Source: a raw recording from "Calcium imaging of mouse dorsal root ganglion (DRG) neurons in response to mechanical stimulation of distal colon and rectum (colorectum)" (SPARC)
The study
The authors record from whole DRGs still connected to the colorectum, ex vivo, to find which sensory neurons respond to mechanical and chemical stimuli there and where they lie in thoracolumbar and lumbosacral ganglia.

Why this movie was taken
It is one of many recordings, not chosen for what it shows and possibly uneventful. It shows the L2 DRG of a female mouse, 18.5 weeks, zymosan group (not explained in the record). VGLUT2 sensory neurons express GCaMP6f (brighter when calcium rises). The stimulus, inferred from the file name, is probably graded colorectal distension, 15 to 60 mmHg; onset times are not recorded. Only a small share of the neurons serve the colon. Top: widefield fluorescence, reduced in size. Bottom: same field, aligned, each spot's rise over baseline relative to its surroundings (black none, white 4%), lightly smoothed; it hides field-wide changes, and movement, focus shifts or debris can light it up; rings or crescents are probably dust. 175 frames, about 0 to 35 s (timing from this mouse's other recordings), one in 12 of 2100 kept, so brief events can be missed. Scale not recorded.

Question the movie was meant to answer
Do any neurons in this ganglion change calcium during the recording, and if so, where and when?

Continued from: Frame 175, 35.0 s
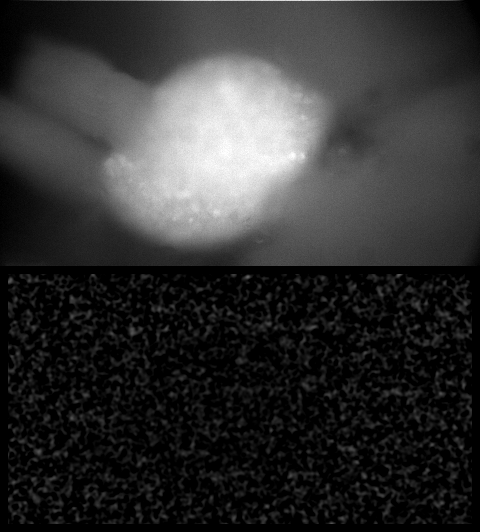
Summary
The L2 ganglion holds sensory somata whose axons link target organs to the spinal cord. Stretch of the colon opens mechanosensitive channels in afferent endings. Spikes that invade the soma then admit calcium, which GCaMP6f reports. Most L2 neurons serve other targets, so few should respond.

The tissue itself probably reveals the stimulus. The ganglion was pulled toward the trunks four times, for about 5 s each, at about 5.2, 11.4, 18 and 24.4 s, and by growing amounts (from a tenth to about two-fifths of a soma diameter). Two other distension recordings of this ganglion show the same four holds, whereas a recording with fluid flow shows one hold of about 22 s. A published protocol for this kind of preparation uses four 5 s pressure steps [PMC6513768].

Against that background a few neurons fired sporadically. One toward the trunks rose at 6.0 to 8.2 s. One near the free-margin somata rose at 7.4 to 8.1 s and again, more strongly, at 14.5 to 15.8 s. A deeper neighbour was active at 15.3 to 16.9 s, and a neuron beside the bright marginal pair at 21.7 to 24.2 s. None answered the largest pull.

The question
Yes, with small signals. Four superficial neurons very probably changed calcium: one just inside the trunk-side margin (peak just under 2% at 7.2 s), one near the free-margin somata (peak about 1.6% at 15.1 s, with weaker rises near 7.8 s and perhaps 3, 10 and 31 s), one close by but deeper (about 0.9% at 16.5 s, with possible rises near 4.2, 11.3 and 31.6 s), and one beside the bright pair (about 0.7% at 22.1 s, again near 23.5 s). The same four places brighten in a fluid-flow recording of this ganglion, weakly for the free-margin neuron, which supports real cells. A fifth rise among the free-margin somata (18.2 to about 21 s) begins with the third pull and is less certain.

No soma responded to the pulls consistently, and some rises came before the first or after the last. Spontaneous firing therefore fits better than distension, although pressure was not recorded. Signals along the trunks and the mid-ganglion crescents are better explained by movement or dust. Deep, weak or very brief responses could be missed.

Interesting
1. The free-margin neuron and its deeper neighbour fired within about a second of each other near 15 to 16.5 s. Colonic inflammation increases coupling among satellite glia, and between some neurons, in mouse DRG [PMC4602093], so coupling is possible. Over the whole movie, however, their timing is no more related than chance would give, and the deeper cell fires without its neighbour in another distension recording. Confidence in coupling is low. Count paired events in all 2100 frames against shuffled times, then repeat with a gap-junction blocker and in non-zymosan mice.

2. The ganglion's four pulls probably mark the four distension steps. I am confident of the movement and fairly confident of its cause. Record pressure together with tissue position; if they match, movement could date the stimulus in other recordings that lack onset times.

3. The two brightest marginal neurons kept a steady glow throughout. They may contain more indicator, have high resting calcium, or simply lie under less haze. A soma immediately beside them brightens by about 3% in another distension recording, so cells at this margin can respond. Test the pair with high potassium, measure resting calcium with a ratiometric or lifetime probe, and stain for injury markers such as ATF3.

